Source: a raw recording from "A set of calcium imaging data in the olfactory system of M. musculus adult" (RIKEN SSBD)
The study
In vivo two-photon GCaMP imaging of the adult mouse olfactory system (sensory neuron cell bodies, their axon terminals in glomeruli, mitral/tufted cells), comparing activity during nasal airflow (natural breathing, artificial sniffing or continuous flow) and during odors at several dilutions.

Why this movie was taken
It is one trial of a series pairing benzaldehyde or valeraldehyde (1:100) with periodic or continuous airflow; another trial has the same caption. Here the labels suggest valeraldehyde 1:100 with continuous airflow instead of sniff pulses; the odor itself may be pulsed. The target is mitral/tufted cells, probably dendrites in glomeruli (inferred). GCaMP variant is not recorded; brighter means more calcium. Both panels show the same 509 x 24 µm strip (0.66 µm per pixel, enlarged 3x). Top: gray fluorescence, lightly smoothed. Bottom: dF/F against the 47-52 s mean, blurred 4 µm: black no change, red +30%, yellow +80%, white +150% or more, blue -25%, cyan -50%. There are 207 frames, 0.106 s apart, each the mean of 3 scans, covering 47.0-68.8 s of a 76 s recording. Stimulus times are not recorded; onset near 54 s is inferred from sampled trials of the series. Detector offset, motion and bleaching are uncorrected. The trial was not chosen for its content and may be uneventful.

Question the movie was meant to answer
Does fluorescence along the strip change around the presumed odor period under continuous airflow, and if so where, when and in which direction?

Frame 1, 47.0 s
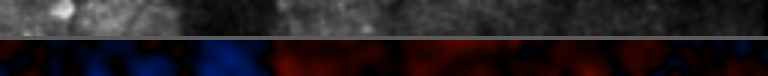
Mitral and tufted cells are the olfactory bulb's output neurons. Each typically sends one apical dendrite into a single glomerulus, where axons of sensory neurons sharing one odorant receptor release glutamate onto it, while periglomerular and granule cell inhibition shapes or suppresses its firing. Spikes and synaptic input admit calcium, which GCaMP reports with a lag of tenths of a second or more. Because many sensory neurons also respond to airflow pressure, each sniff normally packages odor input into a rhythmic burst. Continuous flow should weaken that rhythm, unless the odor itself comes in pulses, so this trial asks whether presumed valeraldehyde still excites or inhibits these cells without sniffing.

The cells now appear to be at rest, before the inferred odor onset. The brightest neuropil, over 100 µm long, is probably dendritic tuft of one or two glomeruli, and the compact bright body within it, roughly 14 µm across, could be a tufted cell soma. A dark gap of about 60 µm, perhaps a blood vessel or unlabelled tissue, separates it from dimmer neuropil that fades toward the far end. Calcium sits slightly below the baseline mean in part of the bright neuropil and slightly above it beyond the gap. These weak differences could be spontaneous or airflow-driven activity, but noise or motion would do the same. In dim tissue such as the gap an uncorrected detector offset would shrink the percentages, so real changes there may be larger than they look.

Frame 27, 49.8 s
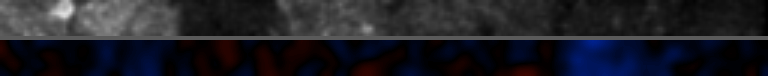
Before the presumed odor, some of the mitral/tufted dendrites are probably already active in brief bursts. Calcium in the dim gap dips slightly, jumps to about +35% at 48.8 s, fades within about 0.3 s, rises weakly once more at 49.4-49.6 s and is near baseline at 49.8 s. The neighbouring dim neuropil takes part more weakly and more briefly: it rises about 12% at 48.8 s, is back at baseline 0.1 s later and rises again at 49.2-49.3 s, just before the gap's second rise. The bright neuropil and putative soma barely change.

These fluctuations fill blocks of roughly 50-100 µm, about the size of a mouse glomerulus. Sister cells of one glomerulus share sensory input and are electrically coupled, so a spontaneous or airflow-driven burst could raise calcium across a whole tuft. The gap is therefore more likely a weakly labelled glomerulus than the vessel suggested earlier, although light from active dendrites out of focus could also explain its flare. A uniform background shift fits poorly, because the equally dim far end rose much less. A far block now sits slightly below baseline, which is too weak to call inhibition.

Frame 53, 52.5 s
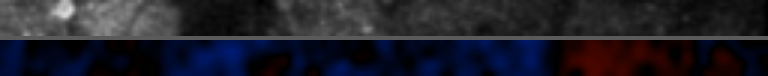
Still before the inferred odor onset, the dendrites show weak, irregular ongoing activity rather than a lasting change. The far block dips at 50.5 s, rises by 50.7 s, dips at 51.1 and 51.9 s and is modestly raised again at 52.5 s, swinging by less than about 10% either way. Its nearer neighbour stays within about 5% of baseline and does not follow or oppose it consistently. Their separate time courses and sharp border suit two neighbouring glomeruli with different receptors, each flickering on its own. These swings are small and fall on dim tissue, so noise or tissue movement remains possible. No steady rhythm is apparent, so continuous flow seems to have removed sniff-paced drive from these tufts.

The neuropil beside the gap is not simply low: it drops to about -10% at 50.0 s and rises to about +10% at 51.8 s, together with a small rise in the gap. Weak shared drive, or light from dendrites spanning both planes, could link them. The gap otherwise rests slightly below baseline, probably because its own 48.8 s flare raised the mean used as baseline. The bright tuft and putative soma hold nearly steady.

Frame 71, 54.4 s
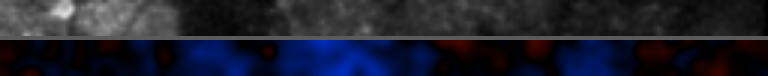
The far glomerulus-sized block, about 80 µm long, probably goes through two quick bursts shared by its mitral/tufted dendrites. Its calcium slips below baseline by 53.1 s, rises to about +15% at 53.6 s and nearly +20% at 54.0 s, then falls below baseline again at 54.4 s. The bursts build before the inferred odor time of about 54 s and resemble the earlier irregular swings, so spontaneous activity or airflow drive explains them better than valeraldehyde.

The neuropil beside the gap also dips at 52.8-53.1 s, recovers, then drops to about -10 to -15% at 54.4 s. Onset of periglomerular inhibition or loss of sensory drive could cause this, but the dip is no deeper than those at 50.0 and 52.8 s, which argues for ongoing irregular activity. Slight axial movement remains possible, since two blocks fall together. The bright tuft and putative soma stay near baseline, showing no clear odor response yet.

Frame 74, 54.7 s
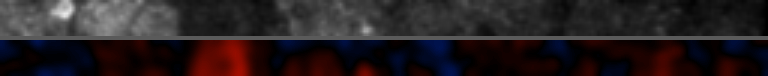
Mitral/tufted dendrites in the dim gap are probably beginning a new burst. Their calcium is a little below baseline at 54.5 s, rises first along one edge at 54.6 s, and reaches roughly +15% across the strip's width by 54.7 s. The rise fills about 40 µm of the gap while the bright tuft's border stays in place, so shared drive to one glomerulus fits better than that tuft sliding sideways. Out-of-focus dendrites could still contribute.

The timing suits early odor-driven excitation, but the same place flared more strongly at 48.8 s, before the presumed odor. Another spontaneous or airflow-driven burst is therefore equally plausible; a sustained rise would favour valeraldehyde.

The neuropil beside the gap regains most of its loss by 54.5 s, and the far block recovers by 54.7 s. Such brief dips weaken the earlier idea of odor-evoked inhibition. The bright tuft and putative soma remain near baseline.

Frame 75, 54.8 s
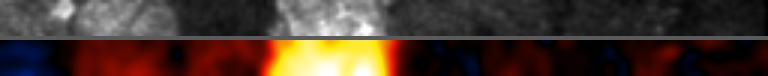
Mitral/tufted dendrites in the neuropil beside the gap are now strongly excited together. Their calcium leaps from near baseline to roughly +80 to +150% within one frame, about 0.1 s, across a sharply bordered block some 80 µm wide, which fits one glomerulus. So fast and uniform a rise probably reflects a synchronous volley from sensory axons sharing one receptor, reinforced by coupling among sister cells. A small bright spot within the block brightens in place and the neighbouring borders hold, so tissue movement is unlikely.

This far exceeds the earlier swings and follows the inferred onset by under a second, making it the first good candidate for a valeraldehyde response. A large spontaneous burst is possible until it persists or recurs.

The gap holds the rise it began at 54.7 s, about +12%, so early odor drive there remains possible. The bright tuft is raised by about as much, perhaps the foot of a response of its own, while the neuropil on the other side of the putative soma slips about 5% and the far neuropil stays near baseline. Strong excitation is so far confined to one glomerulus-sized block.

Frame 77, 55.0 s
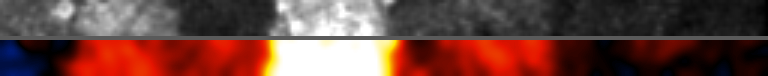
Valeraldehyde, if it is the cause, is now recruiting mitral/tufted dendrites beyond the first glomerulus, one block after another. The strongly excited block climbs to about +150% or more by 54.9 s and holds there. The bright tuft rises to about +35% at 54.9 s, and the dim neuropil just beyond the strong block reaches about +30% only at 55.0 s. Receptors with lower odor affinity would probably drive their glomeruli later and more weakly. Spread of light from the strong block explains this poorly, because the dim neuropil rises most away from it and stops at a sharp far border.

Calcium stays near baseline around the putative soma and slightly below it in the neuropil on its other side. The bright neuropil therefore probably comprises two glomeruli, with the cell between them; that far side may be inhibited, but the dip is small. The gap stays raised by about 20-25%, possibly from out-of-focus light. The strip's far end barely changes, so a bulb-wide brightness shift is unlikely.

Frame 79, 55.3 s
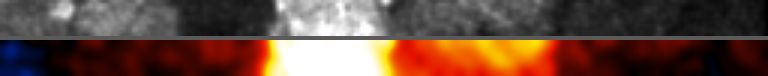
The glomerular responses now diverge: mitral/tufted dendrites stay strongly excited in one block, join late in its dim neighbour, and are already falling quiet in the bright tuft. The neighbour's calcium jumps from about +30% to +70-80% by 55.1 s, then eases slightly by 55.3 s, while fine dendrite-like strands brighten in place within it. The rise still stops at the sharp far border, supporting a second glomerulus-sized unit rather than scattered light.

The bright tuft falls from about +35% to +10%, so its excitation was brief. Its drive probably ended, perhaps cut short by inhibition recruited by the stronger glomeruli; the fall cannot separate these. Because this tuft rose before the neighbour yet more weakly, receptor affinity alone, suggested earlier, explains the order poorly.

The strong block remains at or above +150%, where the map cannot show further growth. A sustained response beginning after the inferred onset strengthens the valeraldehyde reading. The neuropil beyond the putative soma stays slightly below baseline.

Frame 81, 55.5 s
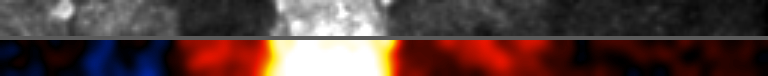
Valeraldehyde, if it is the cause, now sustains strong excitation in only one glomerulus, while mitral/tufted dendrites in its dim neighbour quieten after about half a second. The neighbour's calcium drops to roughly +30% by 55.4 s and about +15% by 55.5 s, lasting longest along its dendrite-like strands. The strong block stays near or above +150% on the map, but its fluorescence dips briefly at 55.4 s and recovers at once, so both glomeruli may have had a short lapse in a shared sensory drive, with the weaker one falling much further. Weaker sensory drive or recruited inhibition could also end the neighbour's burst. Calcium falling by half in 0.1-0.2 s would suit a fast GCaMP; the variant is not recorded.

The bright tuft slips from about +5% to roughly -5 to -10% in patches, possibly early inhibition but still shallow. The gap rises again, to about +20-25%, most clearly away from the strong block, which favours its own or out-of-focus dendrites over light spreading from that block. The neuropil beyond the putative soma returns near baseline, weakening the earlier suggestion of inhibition there.

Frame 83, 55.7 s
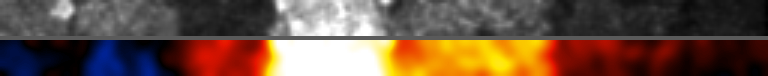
Mitral/tufted dendrites in the dim neighbour of the strong block fire a second burst, so that glomerulus is responding in pulses. Its calcium, low along most of the block at 55.5 s, rises to about +25% at 55.6 s and roughly +50-75% at 55.7 s. It is already at its 55.1 s peak and still rising steeply, and the same dendrite-like strands brighten in place. The earlier quietening was therefore a pause, not the end of its response. The roughly 0.6 s spacing would suit odor delivered in pulses, since no such beat was apparent under the same continuous flow before the odor. Breathing-linked drive revealed by the odor, or a local cycle of excitation and inhibition, remains possible; two bursts cannot establish a rhythm.

The strong block stays near or above +150%, where the map hides all but its brief dip at 55.4 s. The far block is raised only about 15%, perhaps by weak shared drive. The bright tuft is now about 5-15% below baseline in the same patches, which slightly strengthens the case for inhibition or lost background drive there.

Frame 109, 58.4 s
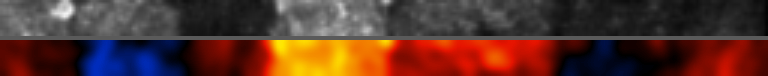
Mitral/tufted dendrites in both responding glomeruli fire in regular pulses, one about every 0.6 s. The dim neighbour peaks at about +85-100% at 55.8, 56.4, 57.0, 57.6 and 58.1 s, and falls to about +25% between. The strong block pulses at the same pace and leads by about 0.1 s: its peaks slip from about +150% at 56.2 s to +130% at 58.1 s, while its troughs deepen from about +125% at 56.0 s to +60% at 58.4 s. So even a beat suggests a common pacemaker, most likely valeraldehyde delivered in pulses, because the same continuous flow carried no such rhythm before the odor. The present low is the trough after the 58.1 s pulse, not the end of the response. Deepening troughs at nearly steady pulse size suggest that sustained drive to the strong block adapts or meets growing inhibition, while each odor pulse still gets through.

Between the putative soma and the gap, the bright tuft stays about 10-20% below baseline in the same patches throughout. Such persistence makes real suppression, through lateral inhibition or lost background drive, more likely than noise. The neuropil beyond the soma swings weakly in the opposite phase, lowest when the other two peak, while its mean creeps up to about +10%; brief inhibition on each pulse would fit. The gap fades from nearly +30% to about +10%, and the far end slowly gains about 15%.

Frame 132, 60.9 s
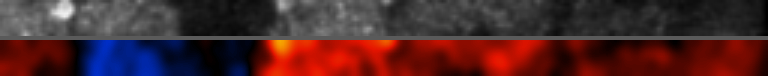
Mitral/tufted dendrites in the two responding glomeruli go on firing in step, with four more pulses at the same 0.6 s spacing. The strong block peaks at 58.6, 59.3, 59.9 and 60.5 s, slipping from about +120% to +110%, with troughs near +40-55%; the neighbour peaks at about +80-90% within about 0.1 s of it and falls to about +25% between. The 58.4 s decline was therefore a trough, not the end of the response.

Unbroken spacing since 55 s favours an outside clock, most likely pulsed odor, over separate local cycles or breathing. The neighbour's pulses barely shrink while the strong block's level keeps sagging, so slow adaptation or inhibition acts mainly on the more strongly driven glomerulus. After the 60.5 s pulse the strong block falls past its usual trough to about +27% at 60.9 s, its lowest since onset, and its neighbour to about +17%; the odor may be ending.

The bright tuft stays about 10-20% below baseline through every pulse, so any suppression is sustained rather than locked to them. The neuropil beyond the putative soma keeps its weak opposite swing and is now about 12% above baseline.

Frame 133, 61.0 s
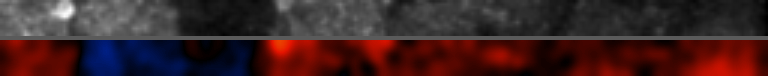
Mitral/tufted dendrites in the strong block are now close to rest, the quietest since their response began. Their calcium falls from about +27% to roughly +10-15% across most of the block, and stays higher around the small bright spot at the gap edge. The fall simply carries on the decay that followed the 60.5 s pulse, so cleared calcium after loss of sensory drive explains it without tissue movement. Earlier troughs turned upward well above this level, which makes odor offset more likely than another pause between pulses; the next pulse would be due about 61.2 s.

The neighbouring glomerulus keeps a patchy +5-15%, and the far end is raised by about 16%, so the decline is not a strip-wide dimming. The bright tuft eases from about -12% to -7%, so its suppression, if real, starts to lift as the strong block's excitation ends. The gap is near baseline.

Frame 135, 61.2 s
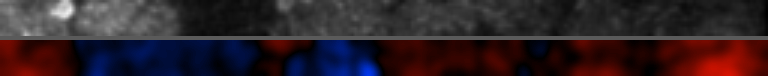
Mitral/tufted dendrites in the strong block have now lost all of their odor-period excess calcium, and much of the block has dropped below its resting mean. Calcium is back at the mean by 61.1 s and averages about -5% at 61.2 s, reaching about -12% in places. Only the small bright spot at the gap edge and its surroundings stay slightly raised. A further pulse is due at about this time on the 0.6 s beat, but none comes in either glomerulus, so the odor pulses have probably stopped.

The undershoot could reflect recruited inhibition or loss of background firing, but the same block dipped as far at 50.0 and 54.4 s, before its strong response, so it need not yet be odor-evoked.

The neighbouring glomerulus fades to about +5%, while the far end stays near +15-20%, again ruling out strip-wide dimming. The bright tuft is only about 5% below baseline.

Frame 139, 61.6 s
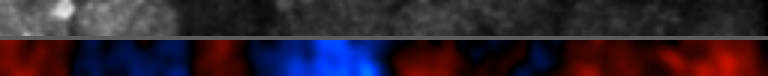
Mitral/tufted dendrites in the formerly strong block are now probably suppressed below their resting activity, not merely released from odor drive. Their calcium sinks from about -5% to -20% on average over 0.4 s, reaching about -25% in the block's core, and even the tissue around the small bright spot at the gap edge falls below baseline by 61.6 s. This is deeper than any dip before the odor. The steady descent suits calcium clearing while firing stays low; in other recordings, reduced sensory drive, inhibition or lost background firing can follow odor excitation. Slow axial drift remains possible.

The neighbouring glomerulus briefly regains about +10% at 61.4 s, then settles back unevenly, so no matching pulse develops. The bright tuft stays at about -5%, close to its usual flicker, which would fit waning lateral inhibition. The neuropil beyond the putative soma stays about 10-15% above baseline, so it has not been silenced. The gap's rise to about +10% is within its usual range.

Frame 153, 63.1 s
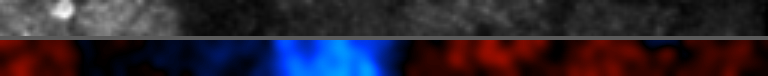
Mitral/tufted dendrites in the formerly strong block sink further into suppression. Their calcium averages about -24% at 62.1 s and -29% by 63.1 s, with the core near -35%, the fall slowing as it goes, with the same patches lowest and fixed block borders. A slowing decline confined to one glomerulus argues against drift of the whole field and suggests that ongoing resting activity has been shut off while residual calcium clears. Recruited inhibition, a slow afterhyperpolarization, or adapted sensory axons no longer responding to airflow could each cause this; the calcium signal cannot separate them.

Next to the dim neighbour, about 50 µm of the far block fires a short burst, reaching around +35% at 61.8 s, still above +25% at 62.0-62.1 s and near baseline by 62.4 s. This exceeds its earlier swings, so it could be an odor-off or disinhibition response, but a single burst could equally be spontaneous.

The neighbour shows only patchy flicker, up to about +15%. The neuropil beyond the putative soma stays about 10% above baseline. The bright tuft is back at baseline, so its earlier suppression has lifted while the strong block's deepened.

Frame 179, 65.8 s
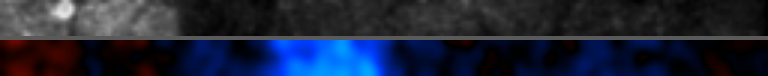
Mitral/tufted dendrites in the formerly strong block remain silenced, with no sign of recovery. Their calcium levels out at about -30%, or -35% in the core, throughout these 2.7 s, within the same borders, and the frame-to-frame flicker seen there before the odor has almost gone. A steady, quiet floor suggests that ongoing firing contributed much of the pre-odor mean and has now stopped. Lasting inhibition, afterhyperpolarization or sensory axons left insensitive to airflow remain possible; the plateau lengthens the suppression without separating them.

The other dim glomeruli keep flickering, so the silence is local. The far block rises to about +15% at 63.5 s, falls back by 64.0 s and is slightly below baseline at 65.4 s; the dim neighbour reaches about +10% at 63.6 s and then hovers near baseline. The gap flashes to about +10% at 63.7 and 64.7 s. These small, unsynchronised swings resemble pre-odor activity and show no renewed odor pulse. The bright tuft stays near baseline, and the neuropil beyond the putative soma drifts back from about +9% to +5%.

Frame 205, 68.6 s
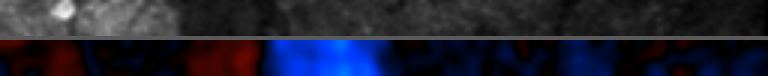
Mitral/tufted dendrites in the formerly strong block stay suppressed more than seven seconds after their excitation ended, but recovery has probably begun. Their calcium leaves its floor of about -30% after 66 s and eases to roughly -25% by 67.5 s and -22% by 68.6 s, within the same borders. Some of the lost flicker returns too, with small upward steps at 66.3 and 68.4 s, as if ongoing activity were resuming. Slowly waning inhibition or afterhyperpolarization, or resensitizing sensory axons, could allow such a return; the change is small and slight drift could mimic the slope.

Other glomeruli keep their resting flicker. The dim neighbour rises to about +7% at 66.3 s and 67.7 s, and the far block to about +10% at 66.3, 67.4 and 68.3 s, sharing only the first swing clearly. The gap reaches about +15% at 68.2-68.3 s while the strong block stays low, so light spreading from that block cannot explain this rise.

Overall, the presumed odor period brought regularly pulsed excitation to two neighbouring glomeruli despite continuous flow, then lasting suppression in only the stronger one. Without recorded stimulus times, valeraldehyde remains the likely rather than proven cause.

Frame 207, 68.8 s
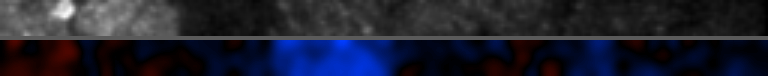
Mitral/tufted dendrites in the formerly strong block are probably still suppressed, but their calcium keeps creeping back toward rest. It eases from about -22% at 68.6 s to about -16% at 68.8 s, the shallowest since just after the odor response ended, while the block's borders hold. This 0.2 s step alone is near flicker size, but it continues the rise from about -30% since 66 s and slightly strengthens the case for recovery. Waning inhibition or afterhyperpolarization, or returning sensory drive, could produce it; slight axial movement is not excluded.

The gap meanwhile falls from about +7% to slightly below baseline, so a strip-wide brightening cannot explain the block's rise. The gap's swing is within its usual flicker, as are the weak changes in the neighbour and far block. The movie ends before the strong glomerulus regains its resting calcium, so the suppression's full duration remains unknown.

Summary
Mitral and tufted cells gather sensory axon input in glomerular tufts, where sister cells share drive and coupling, and local inhibition shapes their output. From 47 to 54.7 s, their dendrites showed weak, irregular flicker in glomerulus-sized blocks, plus a brief flare near 48.8 s. At 54.8 s one block about 80 µm wide was strongly excited within about 0.1 s, reaching about +150% or more by 54.9 s. The dim neighbour joined at 55.0-55.1 s. Both then pulsed together about every 0.6 s until 60.5 s, some ten pulses in all: the neighbour mostly between about +25% and +80-100%, the strong block from near +150% down to peaks of +110% and troughs near +40%. The bright tuft rose briefly to over +30%, then stayed about 10-20% below baseline until about 61 s. The neuropil beyond the putative soma swung weakly in the opposite phase and ended about 12% raised. The strong block lost its excess calcium by 61.1-61.2 s, sank to about -30% by 63 s, levelled out and recovered partly, to about -16%, by 68.8 s. Its excitation was therefore probably followed by prolonged silencing of resting activity.

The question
Yes: fluorescence changes around the presumed odor period, in both directions. Calcium rises in the strong block from 54.8 to about 61 s and in its dim neighbour from 55.0 s, in regular pulses (54.8, 55.7 and 58.4 s frames). It falls modestly in the bright tuft during this period (55.7 s), then deeply in the strong block afterward (61.6 to 68.8 s). The far block mainly flickers and the gap gains only 10-30%, so the strong response is local.

The movie answers where, when and in which direction clearly. A second trial with the same caption shows the same blocks excited, pulsing and suppressed, which makes chance or drift unlikely. Attribution to valeraldehyde stays indirect, because stimulus times are unrecorded. In a periodic-airflow trial of the same odor, the strong and dim neighbouring blocks pulse every 0.6 s before the odor too, whereas here the rhythm appears only with the presumed odor. Percentages in dim tissue are probably underestimates, because detector offset is uncorrected.

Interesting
1. The most excited glomerulus stayed suppressed for over seven seconds, while its neighbour returned to baseline flicker. In the benzaldehyde trials with continuous flow the same block is also strongly driven, yet its calcium ends above baseline, so strong firing alone, through afterhyperpolarization, is an unlikely cause. In mouse bulb, mitral/tufted suppression usually comes with reduced glutamate input [PMC8059884], so sensory axons left insensitive to airflow are a good candidate. I am confident of the calcium fall, less so of its cause. Imaging glutamate or sensory axon calcium alongside mitral/tufted calcium, with and without GABA receptor block, would help separate these.

2. Two neighbouring glomeruli pulsed together at a steady 0.6 s despite continuous flow. Pulsed odor is the likeliest clock, because the beat is missing before and after the odor. I am confident of the rhythm and shared timing, moderately so of the cause. Recording odor concentration and respiration would test this.

3. The bright tuft was briefly excited, then dipped while the others were active and recovered as the strong block fell silent. This could be lateral inhibition between glomeruli, or loss of its own drive. The dip repeats in the second trial, so I am fairly confident it is real, but less so of inhibition. Optogenetic activation of the strong glomerulus alone would test it.

